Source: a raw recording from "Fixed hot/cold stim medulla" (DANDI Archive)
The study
The authors image live larval zebrafish while the water flowing past them is warmed and cooled, to ask how medulla neurons represent hot and cold. Optical planes are recorded one after another, each during its own run of the same sequence.

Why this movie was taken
It is one plane (index 3) of that collection, not chosen for its content. Fish 76, 5 days old, nac -/-; Elavl3-H2B:GCaMP6s. The indicator is in neuronal nuclei: each small spot is a nucleus, brighter when its neuron is active. One grey panel aimed at the medulla; neighbouring regions may be included and orientation is not given. 171 frames, each a 6.3 s average, 0-1068 s; 0.893 µm per pixel, so the field is about 400 µm wide. Approximate temperature: 25 °C at start; cools to 19 (28-78 s), back to 25 (104 s); 30 (162 s), 28.7 (195 s), 33.5 (224 s), drifting to 31.8 (318 s); cools to 19 (412 s), cold until 496 s; 25 (544-626 s); 32 (662-733 s); 25.7 (809 s), 24.2 (871 s), 18.7 (924 s), cold until 971 s; 28 (1008-1023 s), 25.4 (1051 s), 29.6 (1068 s). Averaging hides fast events; no motion or bleaching correction; contrast is fixed; speckle is noise and focus may drift.

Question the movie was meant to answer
Does nuclear fluorescence in this plane change with water temperature, and if so where and when?

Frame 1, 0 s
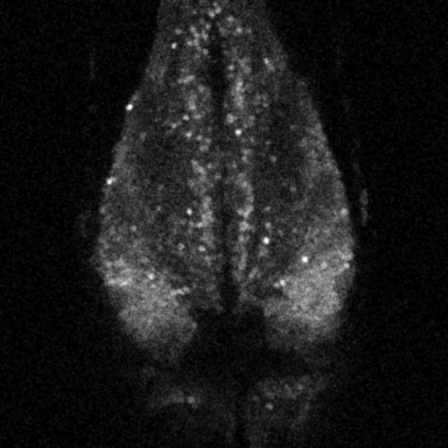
This is the hindbrain of a living larva, seen in a horizontal plane. The narrowing end is probably the caudal medulla running toward the spinal cord. The two dense, paired masses at the broad end are probably granule-cell-rich cerebellum, and the tissue beyond the dark gap is probably midbrain. Neuronal nuclei form columns on either side of the dark midline; the dim zones lateral to them are probably mostly neuropil, where axons and dendrites lack the nuclear indicator.

In earlier larval zebrafish work, trigeminal sensory neurons carry skin temperature into the hindbrain, where circuits transform it into signals that shape swimming. Calcium entering an active neuron reaches its nucleus and brightens GCaMP6s, but this nuclear signal rises and falls over seconds, so it reports sustained activity rather than spikes. The cooling and warming sequence tests whether neurons follow temperature itself, its change, or only hot or cold.

At 25 °C, before the first cooling, most nuclei are dim to moderate, with isolated bright ones in the medial columns, near the cerebellar masses and along the lateral edges. These may be tonically active or simply express more indicator; one frame cannot separate the two. The cerebellar glow probably reflects tightly packed nuclei. This is the baseline for later comparisons.

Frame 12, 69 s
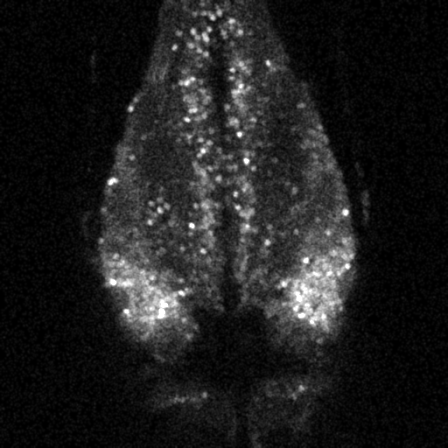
As the water cools from about 25 °C toward 19 °C, neurons on both sides of the hindbrain become more active. The strongest recruitment is in the paired cerebellar masses: scattered nuclei stand out by 44 s, about 16 s into cooling, and by 69 s many are bright on both sides. If these are granule cells, mossy fibres are probably bringing them cold-related sensory or motor signals.

More nuclei also brighten in the medial columns, especially caudally. In one lateral hindbrain zone, a lone active nucleus at 38 s becomes a small cluster by 69 s, without an equally clear partner across the midline. Meanwhile, a few nuclei bright at baseline have dimmed, and others flared before cooling, so some activity is independent of it.

Slight focus drift may swap individual nuclei, but hardly explains the progressive, bilateral cerebellar rise. The gradual build-up could reflect cold itself, continued cooling or slow nuclear calcium accumulation; rewarming will help separate these.

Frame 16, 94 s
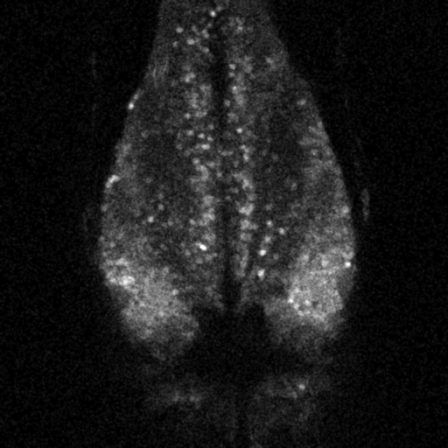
The cold-associated activity collapses as the water begins to rewarm. Many cerebellar nuclei on both sides stay bright through 75-82 s, around the 19 °C minimum, then fade by 88 s and further by 94 s, leaving mostly diffuse glow although the water is still below 25 °C. The caudal medial columns dim too, and the lateral cluster holds until 88 s before shrinking to about one clear nucleus. Because nuclear GCaMP6s decays slowly, the excitatory drive probably fell soon after cooling stopped. That argues against simple calcium accumulation, but with no cold plateau here, neurons driven by cold and by falling temperature remain hard to separate.

Other neurons do the opposite. A short row of nuclei beside the rostral medial column, on the side opposite the lateral cluster, begins to re-emerge at 88 s and is distinct by 94 s. Two of its nuclei were already bright at 13-25 s, before cooling, and dimmed by 75-88 s. The row may therefore prefer water near 25 °C or be released from cold-driven inhibition, rather than respond to warming as such.

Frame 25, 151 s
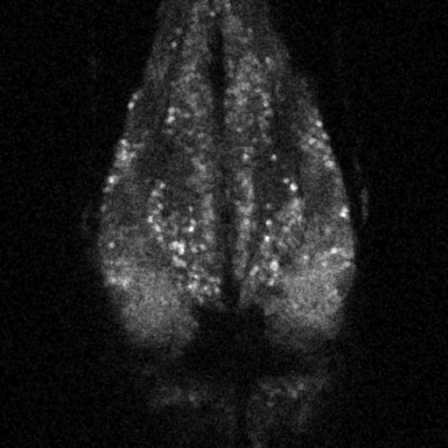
As the water passes 25 °C and warms toward 30 °C, a new population appears on both sides of the rostral hindbrain. Up to 138 s change is modest: some caudal medial nuclei brighten, a few neurons beside one cerebellar mass flare, and the short row seen at 94 s weakens but persists. By 151 s, at about 28 °C, curved bands of bright nuclei flank both rostral columns, lateral-edge nuclei have brightened on both sides, and many caudal medial nuclei have lost their signal. The cerebellar masses stay mostly diffuse.

Bilateral onset would fit warming-driven neurons crossing a threshold, or premotor circuits engaged as heat triggers swimming attempts, which are not visible here. The caudal columns broaden in the same frame, so a brief movement is possible. Focus drifted after the first rewarming, but by 151 s the plane is back near its starting depth, where these bands were dark before the first cooling, so newly exposed nuclei are an unlikely explanation. An adjacent plane of this fish, recorded separately, gains similar bands at this temperature. The row's persistence also makes it weak evidence for warming alone.

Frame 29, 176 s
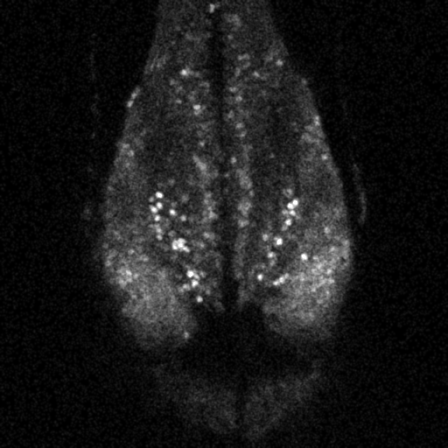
The rostral hindbrain neurons stay active as warming peaks near 30 °C and the water then cools very slightly. From 157 s the bands on both sides resolve into beaded chains of bright nuclei, and many of the same cells hold their signal from 163 to 176 s. Sustained nuclear calcium at a nearly steady temperature would fit neurons encoding warmth itself, or a lasting motor or arousal state, though slow GCaMP6s decay could also carry over activity from the warming ramp.

Other activity is briefer: a caudal extension of one band is bright at 157 s and mostly faded by 170 s, and most lateral-edge nuclei dim by 163 s. The cerebellar masses remain largely diffuse, with only a few active cells, mostly at their borders, unlike during cooling.

The caudal medial columns, which brightened in the cold, dim on both sides to below their 25 °C level by 163 s and stay dim. Warmth therefore probably withdraws drive from them while it recruits the bands. Focus drifts gradually from 163 s, so single-cell losses are ambiguous, but the bands outlast that drift, making activity more likely; later cooling remains the decisive test.

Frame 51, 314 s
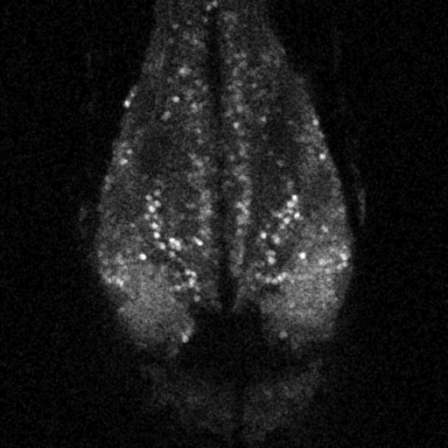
The rostral hindbrain bands stay bright for more than two minutes of warmth, and their brightness follows the water, making slow GCaMP6s decay an unlikely explanation. The chains are weakest at 182-195 s, near the 28.7 °C dip, strengthen at 201 s as heating resumes, are brightest on both sides around 207-226 s, toward 33.5 °C, and hold nearly that level to 314 s. Such graded persistence fits tonic warm-driven activity more than a response to rising temperature alone. Focus also returns from a drift around 201 s, so part of that rise may be optical.

The cerebellum behaves differently: nuclei along the lateral part of one mass flare at 220 s, near the heat peak, and mostly fade by 245 s, perhaps following rapid heating or a movement. From 232-245 s, as heating ends and the water starts drifting down, a few nuclei at the margin facing the midbrain brighten on both sides. The caudal medial columns stay dim throughout. Lateral-edge nuclei flash in isolated frames, as at 201, 226, 245 and 276 s, each time with a brief broadening of the caudal columns, so heat-provoked movements probably contribute.

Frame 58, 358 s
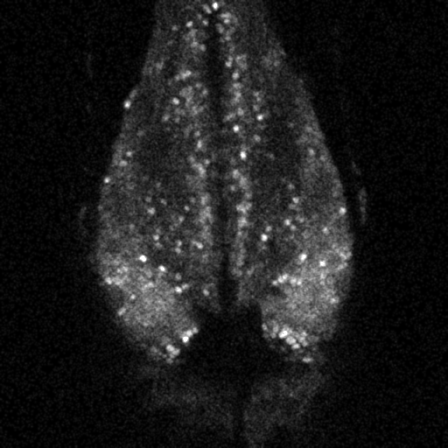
The system switches from its warm-associated to its cooling-associated pattern while the water is still warm. The rostral hindbrain chains are bright, even slightly fuller, at 327 s, but by 339 s, at roughly 29 °C, many of their nuclei have dimmed on both sides, and they keep fading to 358 s. This supports warm-driven activity over strong expression alone and makes a lingering arousal state less likely. They first brightened near a similar temperature, which would suit a warm threshold, though inhibition by cooling is equally possible.

Meanwhile, paired clusters along the cerebellar margin facing the midbrain are bright by 339 s and persist, and caudal medial neurons build up from 346 s, repeating their first-cooling response. Recruitment near 26-29 °C points to falling temperature, not cold itself, as the probable drive.

The plane keeps a steady depth from 314 to 358 s, and bright landmark nuclei beside both cerebellar masses stay put, so the exchange of active cells reflects neural activity rather than focus.

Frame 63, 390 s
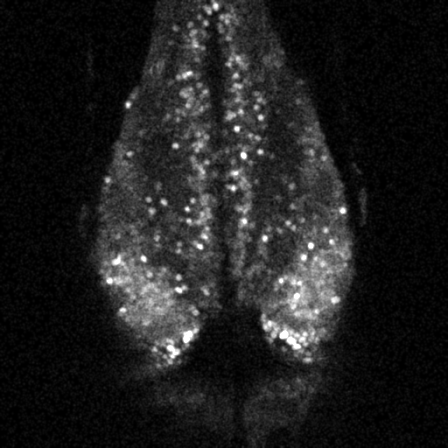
Cooling-associated activity deepens as the water falls from about 26 °C toward 22 °C. On both sides, the clusters along the cerebellar margin facing the midbrain brighten and gain active nuclei, most clearly from 377 s. Growth during continued cooling fits recruitment by increasing cold, but also slow nuclear calcium build-up under a steady cooling drive; the coming cold plateau should separate these.

The cerebellar masses join in. Nuclei emerge within both from about 371-377 s, and by 390 s, near 22 °C, roughly as many are bright as at the same temperature in the first cooling. The strong margin response is what differs: it was nearly absent when cooling began from 25 °C, so starting from warmth may matter for those cells. More medial-column neurons also stand out, including rostral ones on both sides of the midline.

Meanwhile, some remaining nuclei of the rostral warm-associated bands dim further, though several cells among them brighten, so this region is probably mixed rather than uniformly warm-driven. The outline stays stable, making a large depth shift unlikely; small focus changes could still affect single nuclei.

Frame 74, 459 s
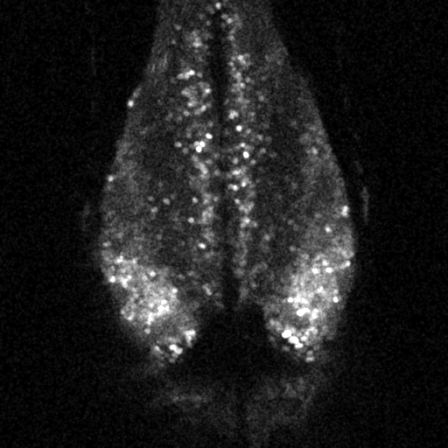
The cold plateau separates two cooling responses. Within both cerebellar masses, recruitment that began during cooling is largely complete by about 408-427 s, as the water levels near 19 °C, and then holds to 459 s, more than 40 s into steady cold. If these are granule cells, they probably receive a sustained cold-related signal, since a response to falling temperature alone should already be waning. Slow calcium decay or a lasting behavioural state could also contribute.

The clusters at the margin facing the midbrain do not hold. They peak around 415 s, stay strong through 427 s, then thin on both sides by 446-459 s, leaving a bright core. The medial columns, now densely active on both sides, also peak around 402-427 s and weaken somewhat, most clearly caudally, although a few mid-hindbrain cells brighten by 459 s. This suggests partial adaptation or sensitivity to cooling rate, so the earlier preference for falling temperature over cold holds at most for some neurons.

Scattered rostral hindbrain nuclei lateral to the columns also fade, including remnants of the warm-associated bands. Slight tissue displacement makes single-cell losses uncertain, but hardly explains such bilateral, population-specific timing.

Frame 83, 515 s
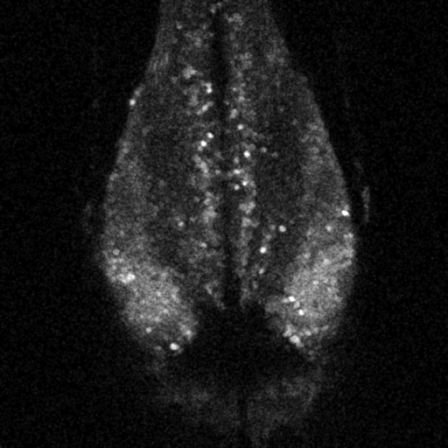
The cerebellar cold response holds through the plateau and collapses once rewarming begins. Many nuclei in both masses stay bright to 490 s, well over a minute after the water settled near 19 °C, which strengthens the case for a sustained cold signal over a response to cooling. They soften by about 503 s and are mostly diffuse by 515 s, at roughly 21 °C. As in the first cycle, activity is lost while the water is still cold. A fixed threshold fits poorly, because on the way down these masses were already active at 22-23 °C, and slow GCaMP6s decay would delay rather than advance the loss; rewarming may actively withdraw the drive. The margin clusters thin to a few bright nuclei, and caudal medial neurons dim, while several mid-hindbrain medial nuclei persist.

The short row beside one rostral medial column, probably including some cells of the row seen at 94 s, is distinct again by 515 s. That repeat supports a response to rewarming or release from inhibition, but its appearance at 477 s, in steady cold, shows that warming is not its only trigger. The warm-associated bands have not returned, as expected this far below their apparent threshold. Landmark nuclei stay put, making a large depth shift unlikely.

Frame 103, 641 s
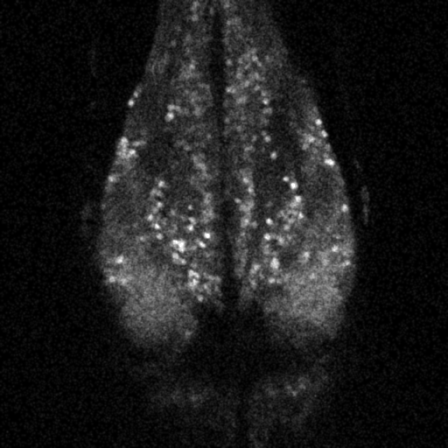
At a steady 25 °C the hindbrain stays largely quiet, then its warm-associated network switches back on as heating resumes. From 534 to 622 s both cerebellar masses are diffuse and the rostral bands absent. By 641 s, at roughly 28 °C, beaded chains of active nuclei flank both rostral columns, with lateral-edge clusters on both sides. Because warming from 19 to 25 °C did not recruit the bands, they probably need warmth above about 25 °C, not just rising temperature, although heat-evoked motor drive remains possible.

The 25 °C plateau is not silent: two nuclei beside a rostral column flare at 578-597 s, one beside a cerebellar mass shines from 559 to 622 s, and caudal medial neurons stay active. In the short row, nuclei bright at 515 s fade by 534 s, but others that also glowed before the first cooling shine through the plateau, so part of the row seems to favour water near 25 °C rather than warming.

The caudal columns broaden at onset as they did at 151 s, so heating may provoke a brief movement. Focus drifted around 550 s and had returned by 622 s without revealing the bands, and the onset itself finds the plane near its usual depth. That favours real recruitment.

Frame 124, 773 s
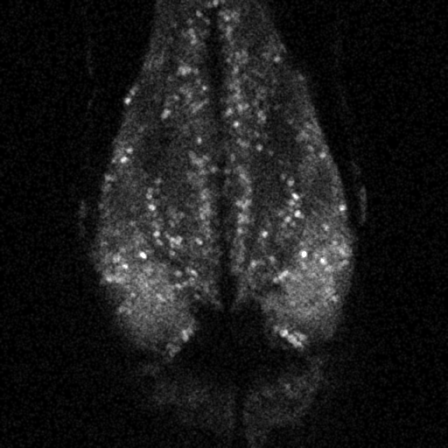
The warm-associated network holds through its second plateau, then hands over to the cooling-associated one while the water is still warm. Chain nuclei flanking both rostral columns stay bright from 666 to 729 s at about 32 °C, as expected of tonic warm-driven neurons. Lateral-edge clusters seen at 641 s have already shrunk by 666 s, so they are either transient or were exposed by the tissue shift during heating.

Once cooling starts, the chains dim on both sides by 754 s (roughly 30 °C) and thin further by 773 s (about 29 °C), though several cells remain lit. Clusters along the cerebellar margin facing the midbrain strengthen over the same period, one side leading at 754 s and both bright by 773 s, while caudal medial neurons stand out. This repeats the 339 s switch, supporting falling temperature as the margin's main drive, although a few margin nuclei were already active at steady 32 °C. The cerebellar masses remain mostly diffuse.

Landmark nuclei beside both masses persist from 666 s, so focus alone is an unlikely cause. Slow GCaMP6s decay may mask how quickly warm drive fell.

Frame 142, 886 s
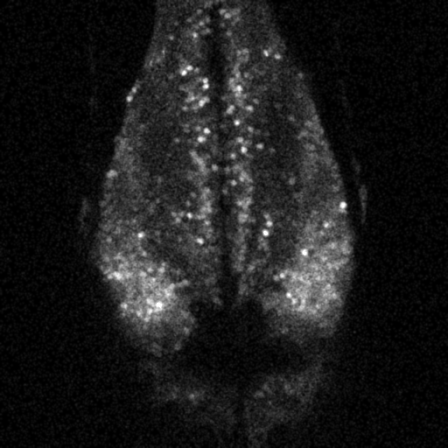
The hindbrain passes through near-neutral temperature and then switches on its cerebellar cold response as faster cooling resumes. The warm-associated rostral chains fade through 810-829 s and are almost gone by 848 s, near 25 °C, again fitting a need for warmth. The clusters at the margin facing the midbrain stay strong at 792 s, shrink to a few nuclei by 829 s and are nearly lost by 867 s as cooling slows. That fits rate sensitivity, but they have not returned by 886 s despite renewed cooling, so adaptation, a delay or a preference for cooling from warmth is also possible.

Both cerebellar masses remain mostly diffuse until 867 s, then many nuclei brighten by 886 s, at about 22.6 °C. Bright nuclei were similarly numerous near 22 °C in both earlier coolings, so the masses join in at a reproducible temperature whether cooling starts from warm or neutral water, and steady cold is not required. Medial-column neurons also strengthen. The landmark nucleus beside one mass persists while its partner fades by 848 s, so focus may affect single cells.

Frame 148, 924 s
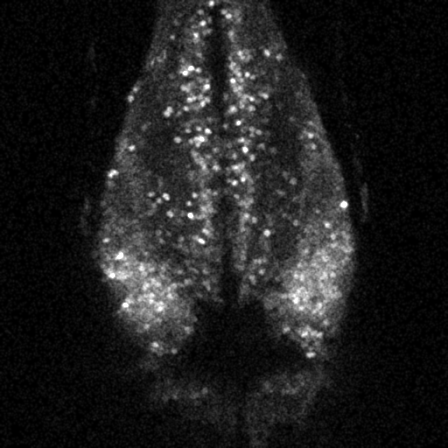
Cold-associated activity becomes widespread in the hindbrain as the water falls from about 22.6 to 18.7 °C. Medial-column neurons, several of them active before the cerebellar masses, are recruited progressively on both sides, most densely in the caudal half by 917-924 s. A scattered group lateral to one rostral column emerges from 905 s with a weaker partner across the midline, and may be the lateral cluster of the first cooling. The parallel build-up fits a shared cold-related input better than spread from the cerebellum.

The margin clusters facing the midbrain do return, one side from 898 s (about 21 °C) and the other by 911 s, strengthening to 924 s. Their late recovery argues against an exclusive preference for cooling from warmth; recovery from adaptation or accumulating cold drive is more likely. Both cerebellar masses stay active.

Some cells lose activity: nuclei bright beside both masses at 886 s fade by 911 s, and the short row shrinks to one bright nucleus. Cold may inhibit them, though a slight focus change could contribute; it hardly explains the graded, bilateral recruitment.

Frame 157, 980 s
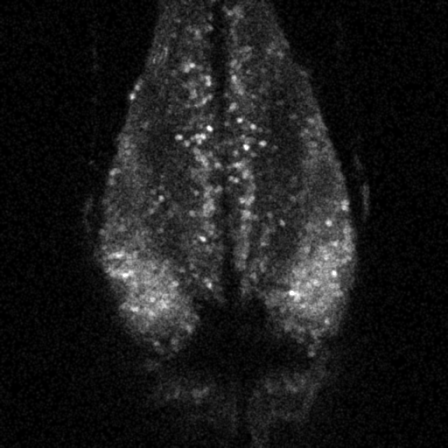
The hindbrain's cold response splits into adapting and sustained parts during the plateau, then collapses as rewarming starts. With the water near 19 °C, the rostral lateral group begins fading around 942-955 s. The two margin clusters facing the midbrain differ: the larger peaks near 942 s and then thins, while the smaller holds to about 967 s. The medial columns weaken from their 930 s peak, most clearly caudally by 961-967 s. These declines precede rewarming, so the cells involved probably adapt to cold or partly follow cooling rate. Cerebellar nuclei instead stay active on both sides through 974 s, repeating the second plateau and fitting a sustained cold signal.

By 980 s, at roughly 20 °C, the masses are much more diffuse, the margin clusters nearly gone and the caudal columns dimmer. Given slow GCaMP6s decay, excitatory drive probably fell as warming began. Smeared nuclei in one mass suggest movement, which may exaggerate the loss, but a persistent group of mid-hindbrain medial nuclei stays sharp, as at 515 s. The warm-associated bands remain absent, as expected at this temperature.

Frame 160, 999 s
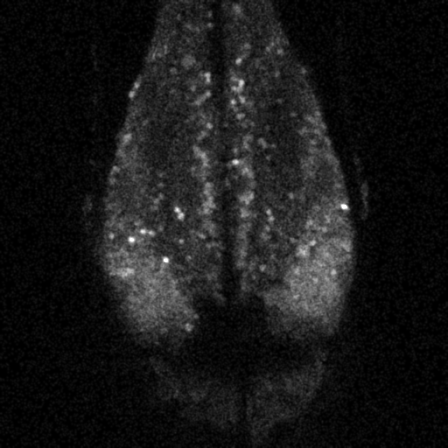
Rewarming shuts down the rest of the cold-associated network and engages a sparse set of other neurons before the warm-associated bands return. The cerebellar masses become almost uniformly diffuse and the margin clusters facing the midbrain vanish by 993 s, at roughly 24 °C. The mid-hindbrain medial group also dims from 986 s and is mostly gone by 999 s (about 26 °C), so its sharpness at 980 s reflected a later loss, through longer drive or slow GCaMP6s decay, rather than lasting activity.

Meanwhile, a nucleus beside one cerebellar mass brightens from 986 s, a pair lateral to the rostral column on that side joins at 993 s, and a few neighbours follow. Across the midline, part of the short row re-emerges at 986 s, and a lateral-edge nucleus strengthens by 999 s. Release from cold-driven inhibition or sensitivity to rising temperature could explain these; for the row, a preference for intermediate temperature is as likely, since some of its cells also glowed at steady 25 °C. The midbrain outline changes too, so focus may contribute, but it poorly explains such staggered recruitment.

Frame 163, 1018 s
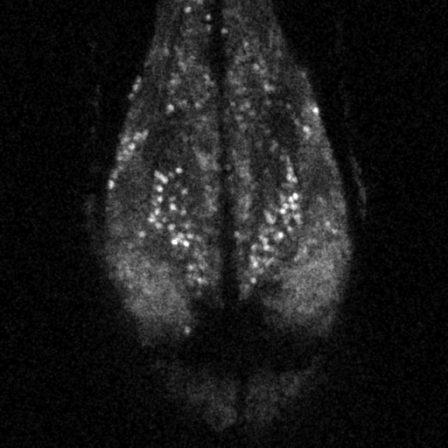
The warm-associated network reappears for a third time, abruptly, with the water near 28 °C. At 1011 s almost none of its nuclei are bright, although the water reached 28 °C about 3 s earlier; by 1018 s beaded chains flank both rostral columns and clusters line both lateral edges. A shared warm drive crossing threshold, or a heat-evoked motor burst, could recruit them this fast.

Before that, the sparse rewarming neurons prove transient: the pair and its neighbours fade by 1005-1011 s, while the short row lengthens at 1005 s and then softens. This would fit sensitivity to rising temperature, but focus is sliding by then. Mid-hindbrain medial nuclei brighten by 1005 s but are largely lost by 1018 s.

That loss coincides with broader caudal columns and blurred medial ones. The plane has been drifting since about 1005 s and is now more displaced than at the earlier onsets, so some gains and losses are optical. The bands, however, were still dark at 1011 s in an almost equally displaced plane, and an adjacent plane of this fish, recorded separately, lights up at the same moment. The onset near 28 °C, as at 151 and 641 s, therefore favours shared activity.

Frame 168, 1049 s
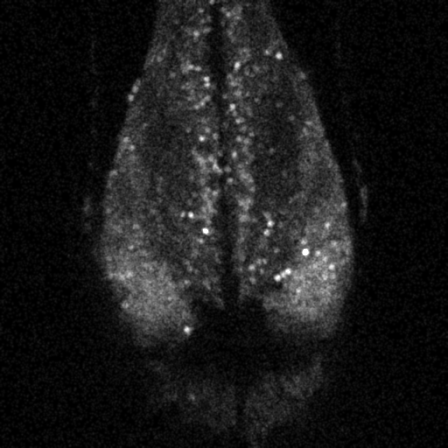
The warm-associated network shuts off almost as abruptly as it appeared. Lateral-edge clusters have largely faded by 1024 s, with the water still near 28 °C, and the rostral bands thin on both sides, leaving only scattered nuclei by 1030 s, roughly 28 °C and just starting to cool. A brief heat-evoked burst would fit, as would weak warm drive withdrawn by cooling. The caudal columns narrow at the same time, but the plane as a whole remains displaced until about 1043 s, so a return of focus does not explain the loss; an adjacent plane of this fish also switches off by 1030 s in its own recording.

As cooling continues toward 25.6 °C, other neurons become more prominent. A short row along the medial border of one cerebellar mass strengthens from 1037 to 1049 s, beside a very bright nucleus, while a lone nucleus at the opposite mass's midbrain-facing margin is bright by 1024 s and stays so. Caudal medial neurons also stand out. Falling temperature may recruit these cells, but focus is returning over 1043-1049 s, and the row and its bright neighbour were also lit near 25 °C at 25 and 609 s, so a preference for intermediate temperature or a refocusing effect is as likely. The masses remain mostly diffuse, and the full margin clusters have not returned.

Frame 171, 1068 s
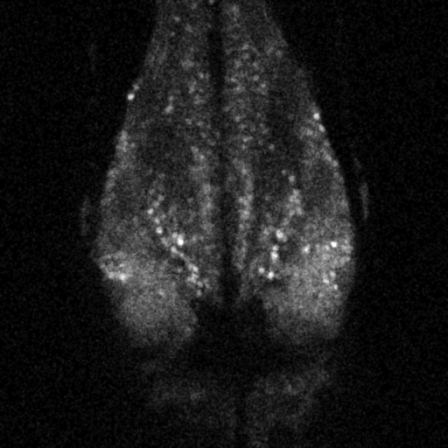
Reheating switches off the cells active in the preceding cooling and brings back the warm-associated network for a fourth time. The row beside one cerebellar mass is still bright at 1055 s, while the very bright nucleus beside it and the opposite margin nucleus have dimmed. By 1062 s, near 28 °C, the row and margin nucleus are largely lost, and only soft, scattered nuclei appear lateral to the rostral columns. By 1068 s, at about 29.6 °C, beaded chains flank both columns, lateral-edge nuclei brighten on both sides, and a cluster flares at the lateral edge of one cerebellar mass.

The repeated onset near 28-30 °C fits shared warm drive or heat-evoked motor activity. The caudal columns broaden and the medial nuclei blur once more, so a brief movement may accompany it, but the plane is back near its usual depth by 1062 s, before the chains are fully lit. Four onsets at nearly the same temperature, from different starting temperatures and focal positions, make a warm-driven population well supported; whether it carries temperature or the motor response to heat remains open.

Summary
Trigeminal input probably carries skin temperature into this larval hindbrain, where separate populations become active as the water cools or warms; nuclear GCaMP6s reports their activity over seconds. In the paired, probably granule-cell-rich cerebellar masses, many neurons brightened in cold (44-82, 377-490 and 886-974 s), joining in near 22-23 °C in each cooling, then dimmed as rewarming began, while the water was still cold. Clusters at the margin facing the midbrain started during cooling from warmth (339 and 754 s), were nearly absent in the first cooling from 25 °C, and thinned during steady cold, suggesting adaptation or rate sensitivity. Medial-column neurons also joined in cooling, and a mid-hindbrain group outlasted the cerebellar response (515 and 980 s).

In warmth, beaded chains of neurons flanked both rostral columns (151-327, 641-767, 1018-1024 and 1068 s). They switched on near 28 °C, brightened further toward 33.5 °C, stayed bright on long warm plateaus and faded on cooling, while caudal medial neurons fell below their 25 °C level. Brief broadening of the caudal columns and lateral-edge flashes recurred only in warmth, probably marking heat-provoked movements. At steady 25 °C the masses and chains were quiet, though scattered neurons stayed active.

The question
Yes. Nuclear fluorescence changes with temperature in this plane, reproducibly and in distinct places. The bilateral cerebellar cold response repeats in three cycles: dense at 69, 408-490 and 917-967 s, mostly lost by 94, 515 and 993 s. The rostral chains are absent at 0, 515 and 980 s and present at 314 and 1068 s. Focus did drift, mostly during and after rewarming, but the chains stayed dark at 25 °C through such a drift (534-622 s) and came on at 151 and 641 s with the plane near its starting depth. An adjacent plane of the same fish, recorded separately, shows similar warm chains and cold cerebellar masses, and a plane from a second fish also has bilateral warm-active hindbrain cells. The movie cannot cleanly separate temperature, its rate of change, thermal history and behaviour, and one uncorrected plane gives no reliable cell-by-cell tuning.

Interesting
1. Margin clusters and cerebellar masses respond to cooling with different timing: the margin weakens in sustained cold while the masses hold. This could mean separate adapting and sustained channels. Moderately sure; their order varied, since the masses led at 886 s and the smaller margin cluster held almost to the end of the last plateau. Test with cold steps of varied rate and length, tracking registered cells.

2. Cerebellar activity collapses early in rewarming, near 20-21 °C in later cycles, although the same masses were recruited near 22-23 °C on cooling. Slow indicator decay would act the other way, so rewarming may withdraw or inhibit the drive. Confident of the timing, not the mechanism. Test by rewarming from different cold temperatures while imaging trigeminal and inhibitory neurons.

3. A short row beside one rostral column appears on rewarming (94, 515 and 986 s), without a clear partner across the midline, but its membership changes and some of its cells also glow at steady 25 °C (13-25 and 547-622 s) and dim in strong heat. These may prefer intermediate temperature rather than signal release from cold. Low confidence; the plane may be tilted. Test with volumetric imaging, tail tracking and several fish; the same recordings would show whether the warm chains follow temperature or the movements it provokes.

